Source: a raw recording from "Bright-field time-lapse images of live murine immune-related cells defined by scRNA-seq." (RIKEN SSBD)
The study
The depositors filmed single live mouse cells in bright field (Nikon Ti2-E, 20x objective), then isolated each with an automated cell picker and assigned its type by single-cell RNA sequencing. One set covers three cell lines (T cell, leukemia, hematopoietic progenitor); the other covers primary peripheral blood mononuclear cells (CD4+ T, CD8+ T and B cells).

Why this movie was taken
It is one recording of many in a collection linking the live appearance of single cells to their sequenced type, and was not chosen for any event. It shows one primary blood CD4+ T cell. There is no fluorescent marker: grey levels are optical contrast and depend on focus. Single panel, one focal plane, 30 frames 1 min apart, 0 to 29 min. The field is a 32 x 32 µm crop, enlarged 4x (bicubic) to 0.08 µm per pixel from 0.32, so fine detail is limited; contrast is fixed and no frames were dropped or averaged. The crop appears to be re-centred on the cell (inferred), so travel across the dish cannot be read. No treatment, stimulus or control is recorded; genotype is not given, and medium, temperature and substrate are unknown.

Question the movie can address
What do the outline, size and internal texture of this cell look like over 29 min, and do they change?

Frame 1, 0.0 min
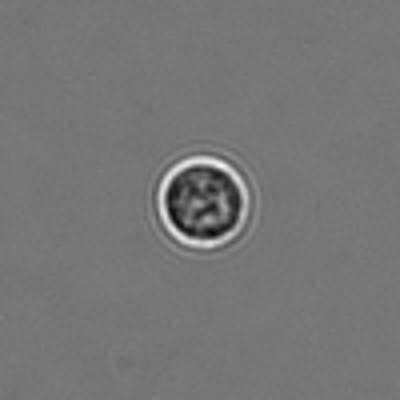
This is a single CD4+ T cell from mouse blood, a helper lymphocyte that circulates in a mostly quiescent state until its receptor meets its peptide on MHC class II. In resting cells of this type, as known from other work, a compact nucleus with clumped heterochromatin fills most of the volume, leaving a thin shell of cytoplasm with a few mitochondria. A cortex of actin, tied to the membrane by ERM proteins, holds the cell round and carries short microvilli. Chemokine or integrin signals can break that symmetry within minutes, producing a leading edge and a trailing uropod, while activation over many hours enlarges the cell.

Here the cell is round and unpolarised, about 6 to 7 µm across, which fits a small resting lymphocyte. Its edge is smooth, with no lamellipod, uropod or bleb, so cortical tension is probably even all round; microvilli would be too fine to see. The mottled interior probably mixes chromatin clumps with organelles, but focus shapes this pattern too, so I cannot assign individual patches. The intact, sharply refractile outline gives no sign of lysis. With no stimulus recorded, the movie asks whether the cell keeps this shape, size and texture for 29 minutes.

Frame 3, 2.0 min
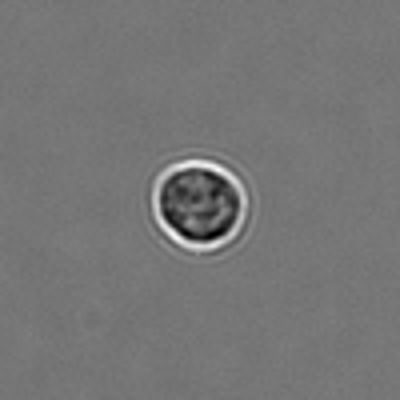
The CD4+ T cell is probably remodelling its actin cortex on a scale of minutes. Its round outline became slightly pointed on one side by 1 min, and by 2 min that point had gone, leaving a broader, faintly angular cell with a flattened flank on another side. Local differences in actomyosin tension or membrane-cortex attachment could do this, so my inference of even tension all round does not hold beyond the first frame. The deformation is well under 1 µm and its site moves, so the cell has not built a stable front or uropod. A slightly non-spherical cell rolling on a weak attachment could give similar outlines.

The interior also rearranged each minute, although a dark bar near the centre seems to persist while changing its tilt. Turning of the cell or nucleus, or organelle movement, would fit, with some contribution from focus. The slight widening is too small to separate shape change from swelling.

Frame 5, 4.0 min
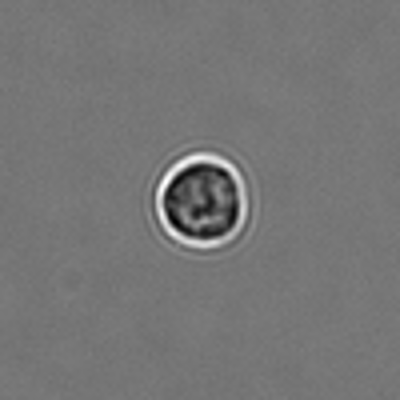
The CD4+ T cell keeps changing shape without committing to a direction. Its long axis swung by about 50° between 2 and 3 min, and it is rounder again at 4 min. The flattened flank also moved, to nearly the opposite side at 3 min and then to two other shallow sites. The projected size stayed within a few per cent, which argues against the swelling I left open. Shifting cortical tension that moves a nearly fixed volume around could explain this, but so could a slightly lopsided cell turning on a loose contact.

The contents probably turned between 3 and 4 min. The central bar had broken into separate dark patches at 3 min, and these fit the hook-shaped pattern of 4 min best if they rotated together by about 40° in that minute. The flattened sites shift by a similar angle, so the whole cell may have turned, although that match is weak in so round an outline and the nucleus alone could have rotated. Organelle movement and small height changes still alter details. No front or uropod has formed, so the cell remains unpolarised.

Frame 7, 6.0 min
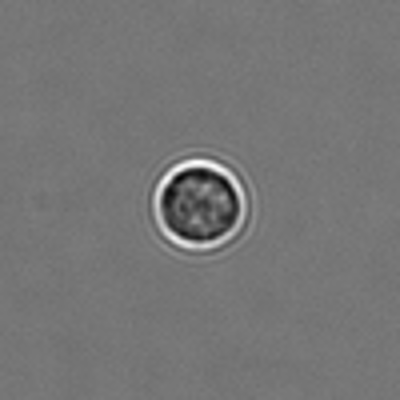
The CD4+ T cell made one more small deformation, then rounded up, as expected if cortical tension pulls the surface back toward a sphere. At 5 min one flank had flattened into a nearly straight edge ending in a blunt corner, where the refractile rim was weaker. By 6 min both had gone and the outline was almost circular, close to its shape at 0 min. A brief local weakening of the cortex, or of its ERM links to the membrane, could let the surface bulge and then be pulled back by actomyosin within a minute. The bulge was too shallow and too sparsely sampled to call a bleb, and a lopsided cell turning its rounder face to view remains possible.

The central dark patches at 5 min plausibly continue the hook seen at 4 min, but by 6 min the interior is finer and lower in contrast. Internal rearrangement, turning or a slight height change could cause that. The projected size stays within about 5%, and no lasting front or uropod has formed.

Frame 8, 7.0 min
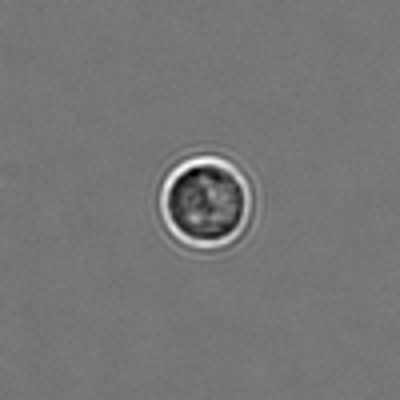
The CD4+ T cell holds its rounded shape into a second minute, so whatever deformed it at 5 min has not returned. The outline at 7 min is the most circular so far, with height and width within about 1%, no flat flank or corner and no clear change in projected size. Fairly even cortical tension would produce this, though a one-minute interval could miss a brief bulge.

The contents probably turn under this quiet surface. The faint patches of 6 min fit the pattern at 7 min best after a rotation of about 25° in the plane, in the same sense as the turn at 3 to 4 min; they now form an irregular dark band just off centre, with a paler, smoother region on one side. Internal change therefore does not need a visible change in outline. The nucleus could rotate inside a still cell, or the whole round cell could turn, which so circular an outline would barely reveal. Organelle movement probably adds to it. The rim looks much the same, which makes a large height change less likely, but a small one could still alter this texture. The cell shows no polarity.

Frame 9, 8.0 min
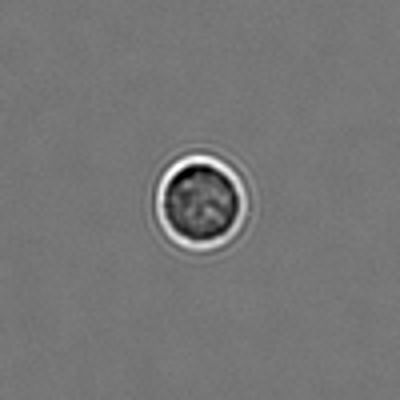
The CD4+ T cell leaves its two-minute rounded phase with another shallow deformation. It is now about 5% taller than wide, and one upper flank is slightly straightened, giving a faintly egg-shaped outline. Its width barely changed, so the projected area rose by only a few per cent, too little to call growth or swelling. A modest imbalance in actomyosin tension could draw the cell out this way, as could a slightly lopsided cell turning. The rim stays smooth, with no lamellipod or uropod.

The interior rearranged more than the outline. The off-centre dark band of 7 min is no longer recognisable, and a pale oblique streak beneath a dark arc now lies on the side that was smooth. Organelle movement or turning of the nucleus or whole cell would fit. The dark margin inside the rim has also become more continuous, so a small height change probably contributes, and I cannot match individual structures across this minute.

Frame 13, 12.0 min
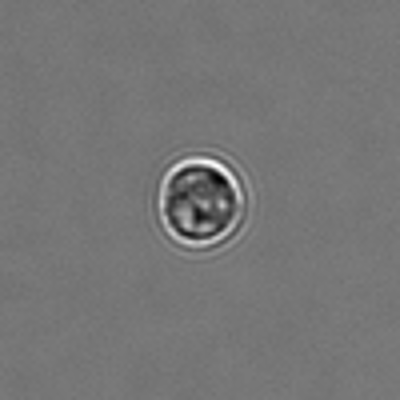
The CD4+ T cell goes through its most active surface changes so far, pushing out shallow, short-lived bulges at different sites. At 9 min one flank bulged into a blunt corner where the refractile rim almost disappeared. By 10 min the rim had largely closed, leaving a slight flattening there. At 11 min a similar weak-rimmed swelling lay about a third of the way round the cell, with another flank flattened. By 12 min the outline was rounder, but the rim had nearly vanished again along one side, close to the 9 min site. In other cells a bleb expands in 10 to 30 s and is retracted over 1 to 2 min [PMC4632591], so transient loosening of the cortex followed by actomyosin recovery fits this pace. One persistent bump on a turning cell remains possible, since the interior matches from 9 to 10 min best after a turn of about 40°.

A dark patch below centre holds its place from 11 to 12 min and may continue the central patch of 10 min, so some internal structure lasts at least a minute. The rim has thinned, and the projected area has fallen by 7 to 10% since 10 min, inner boundary included. A taller, narrower cell or a tilt relative to focus could do this without losing volume, although the gap in the rim makes the edge uncertain. No lasting polarity appears.

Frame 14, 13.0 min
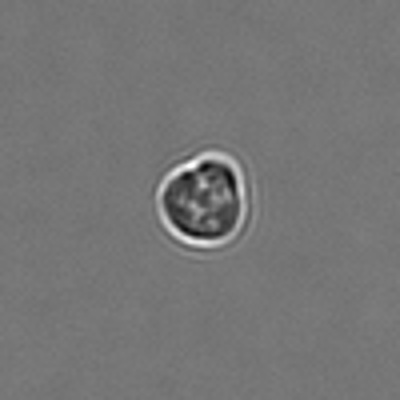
The CD4+ T cell takes on its most sharply indented outline yet, pushing out a rounded lobe beside a notch where the surface has turned inward. The lobe is about 4 µm across at its base and rises a little over 1 µm. Cortical tension alone would smooth out such a notch, so the cell is probably constricting there with actomyosin, while cytoplasm pushes into a softer neighbouring region or actin polymerises beneath it. Unlike the weak-rimmed bulges at 9 and 11 min, this lobe has a complete refractile rim and mottled contents, so it looks more like a broad pseudopod than a clear, organelle-free bleb. A notch turning into view remains possible, but the smooth earlier outlines make it less likely.

The projected area rises by 10 to 14% from the small outline of 12 min, returning to about its size at 2 to 5 min. Spreading or flattening of a fixed volume would explain this as well as swelling would, and the 12 min edge was poorly defined. The dark patch below centre has gone, so it was not a lasting landmark. The cell is asymmetric now, but one frame cannot establish polarity.

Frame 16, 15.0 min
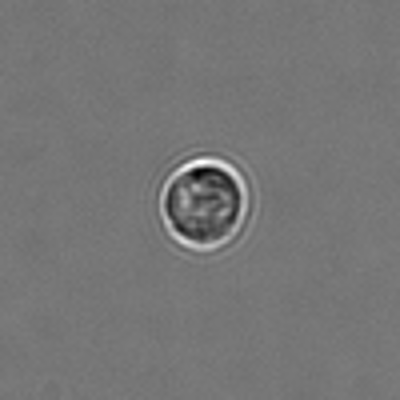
The CD4+ T cell abandons its lobe within a minute and rounds up, so the asymmetry at 13 min did not mature into a stable front. By 14 min the lobe and notch are gone, and the opposite end has drawn into a blunt taper with a weaker, slightly uneven rim along one flank. By 15 min that taper has been absorbed too, leaving a nearly circular cell, only slightly taller than wide. Actomyosin contraction that retracted the lobe may have pushed cytoplasm toward a softer cortex opposite, before tension evened out. The lobe turning out of view is another possibility. The projected area changes by only a few per cent, so redistribution of volume still fits better than swelling.

Inside, a small dark ring near the centre at 14 min gives way to a dark bar in about the same place at 15 min. They may be one structure seen at different tilts, but turning, organelle movement or a height change could also explain this.

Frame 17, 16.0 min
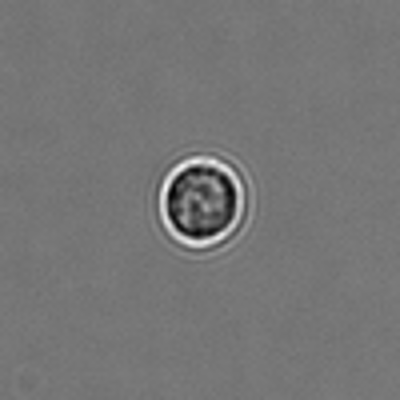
The CD4+ T cell stays rounded and smooth for a second minute, so the lobe and the taper that followed it have not been rebuilt. It is a slight oval, about 7% taller than wide, with no notch, weak-rimmed bulge or uropod. Actomyosin tension has probably become fairly even again, with a small remaining imbalance or a slight turn of the cell accounting for the oval. This is the second two-minute quiet spell, after the one at 6 to 7 min, which suggests that surface activity comes in bouts; one-minute sampling could miss brief bulges.

The cell also presents one of its smallest outlines so far: every contour, inner and outer, encloses 6 to 9% less area than at 15 min. A cell drawn up taller and narrower would look like this at constant volume. The rim has brightened and the dark margin inside it has deepened nearly all round, which supports a change in height relative to focus, so the narrowing is not good evidence that volume was lost.

The central bar of 15 min is gone, replaced by two dark patches separated by a pale oblique streak, so it was not a stable landmark either. Nuclear turning or organelle movement would fit.

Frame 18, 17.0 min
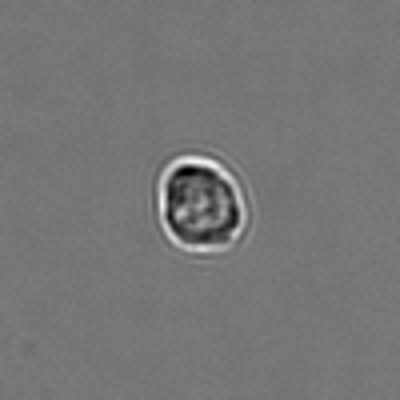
The CD4+ T cell ends its quiet spell within a minute, becoming angular as its cortex deforms at several sites. One end has flattened into a nearly straight edge about 3 µm long that runs into a blunt corner, where the refractile rim is dim and slightly nicked. A neighbouring flank has also straightened, with a faint dent. Turning of the smooth oval seen at 16 min would not easily expose so many new features, so active remodelling is likelier. Actomyosin probably tightens at the nick and dent while cytoplasm pushes into softer cortex at the corner. The corner lies within about 25° of the one at 9 min, on the side where the rim has often been weakest, so either that side yields more readily or a standing tilt dims it.

The cell also spreads: its projected area rises by about 15% in this minute, the largest step so far, from a small outline to the largest yet. Flattening of the taller cell seen at 16 min would do this without swelling, but volume cannot be read. The zone behind the flat edge is greyer than the dark margin elsewhere, which could mean thin, organelle-poor cytoplasm, or a tilt in that end's height. The paired patches and oblique streak of 16 min are no longer recognisable, and one frame cannot establish polarity.

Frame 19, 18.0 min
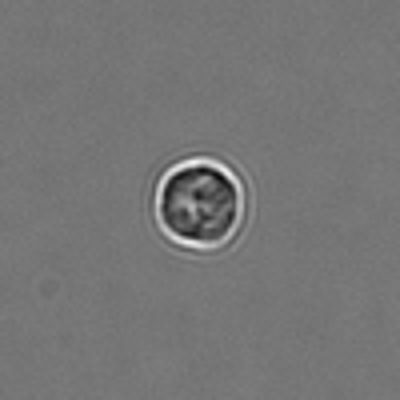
The CD4+ T cell pulls most of its angular shape back within a minute, as it did after the bulges at 5 and 11 min and the lobe at 13 min. The straight edge, nicked corner and dented flank of 17 min have given way to a nearly round outline with a continuous refractile rim, though the rim is still faint near the old corner. Height fell by about 6% with little change in width, so the projected area dropped by 4 to 5%. Cortical tension drawing a spread cell back toward a rounder, slightly taller shape would fit, without any loss of volume.

Recovery looks incomplete: a shallow swelling remains near the former corner, beside a slightly flattened stretch, and the zone inside it is still greyer than the dark margin nearby. This may be the same patch of softer cortex being drawn in, although a turning cell could present a similar contour.

The interior has rearranged again into a dark central spot beside a branching pale area, with no clear match to 17 min. Nuclear turning, organelle movement or a small height change could explain that. The corner did not mature into a front or uropod.

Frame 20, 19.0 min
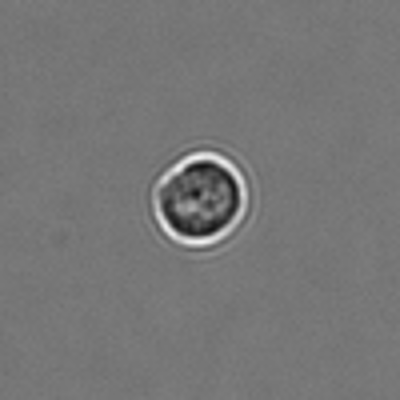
The CD4+ T cell draws in the shallow swelling left at 18 min and pushes out a new blunt corner about a third of the way round its outline. A straight flank about 3 µm long runs into this corner, where the refractile rim dims and the dark inner margin gives way to grey. At the old site the rim and margin are now smooth and continuous. One contracting region may have driven cytoplasm toward softer cortex elsewhere, as suggested after the lobe at 13 min, but independent weakening at the new site would look the same.

The contents probably turned while this happened. The dark spot stays central, but the pale patch and the surrounding texture fit 18 min best after a rotation of about 40° in the plane, opposite in sense to the turns at 3 to 4 and 6 to 7 min. A turn of that size would not carry the old swelling to the new corner, and the outline as a whole does not match after the same rotation. The new corner is therefore more likely local cortical remodelling than the old one swung round, while the nucleus or the whole cell turned. The thicker rim suggests a height change, so the small widening is not clear swelling. The cell still shows no lasting polarity.

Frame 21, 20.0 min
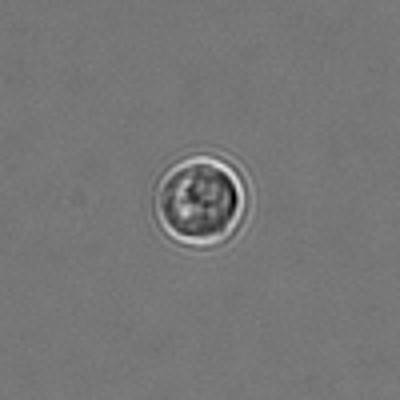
The CD4+ T cell absorbs its newest corner within a minute, again without building a front: the straight flank and blunt corner of 19 min have rounded into a smooth curve. At the same time the refractile rim fades over a broad arc of that side, almost vanishing at its centre, and averages about a third dimmer around the whole cell, the weakest rim so far. Softened cortex at one corner would not easily dim so much of the edge, so the cell has probably tilted or changed height relative to focus. A wide, thin flank is also possible, and actomyosin recovery could still have pulled in the corner. Across the cell, a flattened stretch about 2 to 3 µm long ends in a faint dent, in the same general region as the swelling of 18 min. Tension may be shifting back, but the feature is shallow.

The central dark spot has lengthened, yet it keeps its place beside the pale patch, with a smaller dark spot on its other side much as at 19 min. The nucleus or organelles probably turned by only about 10° while the surface relaxed, which weakens whole-cell rolling as the explanation for losing the corner. With the edge so faint, the slightly smaller outline is not evidence of shrinkage.

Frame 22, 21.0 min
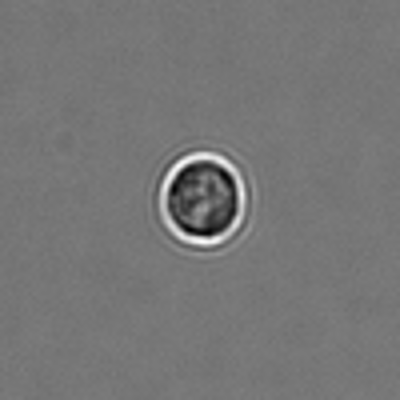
The CD4+ T cell draws out into a mostly smooth oval about 8% taller than wide. The rim that had faded over one side at 20 min is bright and continuous all round, and the dent across from it has gone, leaving only slight faceting along that flank. So broad a recovery within a minute fits the cell righting itself or shifting in height, though cortical recovery at the softened site may contribute; a modest imbalance of actomyosin tension could account for the oval. The cell took a similar form at 16 min, after its lobe and taper, so a smooth oval may be how it settles between bouts, though a lopsided cell turning could look the same.

The outer outline enlarged by a few per cent while the dark inner boundary shrank slightly, so a change in cell height relative to focus is likelier than swelling. The dark spot and pale patch followed from 18 to 20 min are no longer recognisable, replaced by a pale oblique band between dark patches. Nuclear turning, organelle movement or that height change could have ended the match. The cell remains without a front or uropod.

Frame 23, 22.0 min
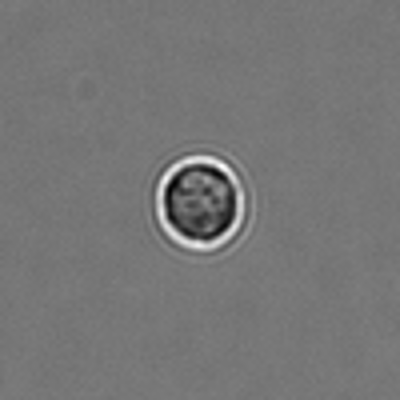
The CD4+ T cell stays a closed, mostly smooth oval for a second minute, a third quiet spell that supports this form as one it settles into between bouts. The refractile rim is complete, and the side that faded at 20 min has stayed bright. Both lower flanks have straightened slightly toward a blunt end, where the inner boundary carries a tiny nick. Slightly uneven actomyosin tension could do this, but it is near the limit of detail. The cell is about 3 to 4% larger in projected area at both its inner and outer boundaries, so it may have spread very slightly; this is too little to call swelling.

Inside, several small dark spots lie in the upper half, sharper than the patches of 21 min. They could be chromatin clumps or organelles. They do not match the earlier pattern dependably, either in place or after a turn, so I cannot say whether the nucleus stayed still. The interior therefore rearranged beneath a quiet outline, as it did from 6 to 7 min, or a small height change brought a different level into focus.

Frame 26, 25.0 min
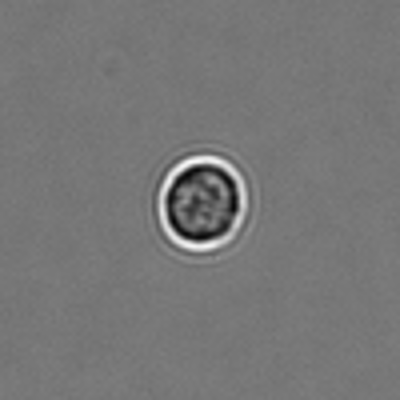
The CD4+ T cell stays mostly rounded but keeps one flank flattened for about three minutes, longer than its earlier corners lasted. At 23 min the cell widened slightly into a faintly polygonal outline, with a shallow indentation on one lower flank. By 24 min that region was a straight edge running into a blunt corner, and at 25 min a shorter flat stretch remains as the cell returns to a slightly tilted oval. Locally sustained actomyosin tension could hold this flank in; a weak contact or a lopsided cell turning slowly could too. The refractile rim stays complete, unlike at the weak-rimmed bulges, and projected size changes by only a few per cent, so there is no sign of swelling or a protruding front.

Three dark patches surround a pale centre at 24 min. Two may persist in altered form at 25 min, but the match is uncertain: internal movement, turning or a small height change could all rearrange them. No lasting polarity appears.

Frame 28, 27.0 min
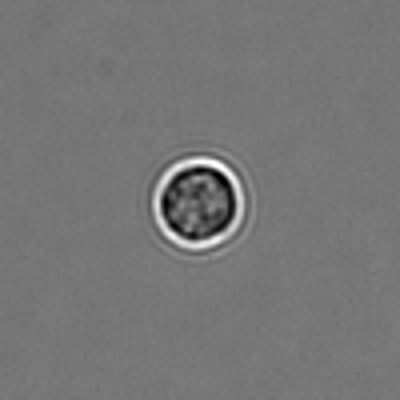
The CD4+ T cell shortens and widens back to a nearly circular form, so the elongation at 25 min was as reversible as the earlier ones. By 26 min height had fallen about 5% and width had risen about 4%, leaving a faintly polygonal outline with a blunt side; by 27 min most of that faceting had smoothed out. The projected area stays within about 3%, which fits cortical tension redistributing a fixed volume, though a slightly oval cell turning end-on could look similar. The flank flattened since 23 min is no longer distinct, only one of several faint facets. The refractile rim stays complete, with no lobe or uropod.

The contents probably turn while the surface rounds. Two dark patches carry over from 25 to 26 min, turned by about 15°, and the pattern of 27 min fits that of 26 min best after a further turn of about 35° in the same sense, as from 18 to 19 min. The nucleus could be rotating inside the cell, or the whole cell could be turning in place; the outline is too nearly round to tell. Organelle movement and small height changes probably account for what does not match.

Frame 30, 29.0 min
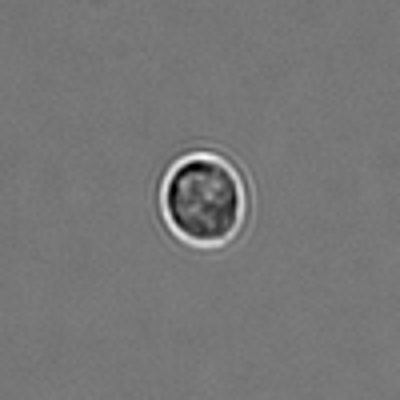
The CD4+ T cell stays nearly circular through 28 min, then deforms within the last minute into a tilted oval about 14% longer than wide. Its lower end flattens into a blunt corner beside a slight dent, where the refractile rim is greyer and the dark inner margin fades. Local actomyosin tightening beside softer cortex could do this, though a lopsided cell turning remains possible. The corner lies on the same side as those at 9 and 17 min, so either that side yields repeatedly or its weaker rim partly reflects a standing tilt. The inner boundary encloses almost the same area as at 27 min while the rim has thinned, so redistributed volume plus a height change is likelier than shrinkage.

The oblique dark bars at 28 min match the pattern of 27 min almost in place, so the contents briefly stopped turning. At 29 min the bars are no longer obvious, but the texture fits 28 min moderately well after a turn of about 45°, which the outline did not follow. The round quiet spell at 27 to 28 min means the oval I proposed as the settling form is not the only one. Over 29 minutes the cell kept an intact outline and showed no sustained growth, deforming in brief bouts without lasting polarity; why is unknown, with no stimulus recorded.

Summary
A resting blood CD4+ T cell, as known from other work, has a nucleus filling most of its volume and an actin cortex tethered to the membrane that holds it round. This cell began nearly circular, 6 to 7 µm across, and then deformed repeatedly and reversibly. Shallow bulges or corners with a weakened rim appeared at 5, 9, 11, 17, 19 and 29 min; those before the last were largely drawn back within one to two minutes, a pace that fits bleb retraction in other cells [PMC4632591]. The most sharply indented shape, a lobe a little over 1 µm high beside a notch at 13 min, was gone by 14 min. Quieter spells came between, at 6 to 7, 15 to 16, 21 to 22 and 27 to 28 min, while one flank stayed flattened from about 23 to 25 min. Local actomyosin contraction and softening of the cortex probably explain this, but a weak rim alone is not proof of softening: at 20 min it faded over about a quarter of the edge as the outline rounded, which fits tilt or a height change. The contents also seemed to turn in the plane, by about 25 to 45° within some minutes. No lamellipod, uropod or lasting polarity formed, and the rim gave no sign of lysis. Another CD4+ T cell in this collection did build a necked protrusion that persisted for many minutes, so such polarity would have been visible.

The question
The movie answers this partly. It is clear for outline: the cell is round to slightly oval and changes shape within minutes (circular at 0 and 7 min, smooth ovals at 16 and 21, a blunt-cornered oval 14% longer than wide at 29; the lobe at 13 min and the angular form at 17 min are the extremes). Size shows no sustained growth: projected area usually stayed within about 5% of its mean, but dipped by about 9% at 12 and 16 min and rebounded by 10 to 16% in the next minute each time. Spreading or a height change could do that; volume was not measured. Texture is partly answered: the mottling often looks new from one minute to the next, yet much of it carries over, nearly in place at 0 to 2, 4 to 5, 11 to 12 and 27 to 28 min, or turned at 3 to 4, 6 to 7, 18 to 19 and 26 to 27 min. Elsewhere it cannot be followed, and turning, organelle movement and focus cannot be fully separated.

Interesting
1. The cell deforms in bouts separated by quiet spells. This could reflect pulsed RhoA and myosin activity, or incidental handling or temperature effects. I am fairly sure of the shape changes, but unsure that they form true bouts. Imaging every few seconds with F-actin and myosin reporters, with and without a ROCK inhibitor, would test this.

2. The corners at 9, 17 and 29 min lay within about 25° of one another, and the flank flattened from 23 to 25 min was on nearly the same side. If the surface turned with the contents, this is not one patch of cortex but one side of the surroundings, perhaps a contact with the dish; a tilt that weakens the rim there is the alternative. Only the lobe at 13 min was followed by a bulge roughly opposite. Confidence is low. Surface beads to track rotation, with 3D imaging of cortical myosin and of the contact, would distinguish these.

3. The contents probably rotate by tens of degrees in a minute, in one sense early (3 to 4 and 6 to 7 min) and in the other later (18 to 19 and 26 to 27 min), and at 18 to 19 min the outline did not clearly turn with them. The nucleus may therefore turn partly independently of the surface, or the whole cell may turn while its cortex reshapes. Confidence is moderate for the turning and low for which part turns. Labelling DNA, mitochondria and membrane in fast z-stacks, with and without microtubule depolymerisation, would test it.

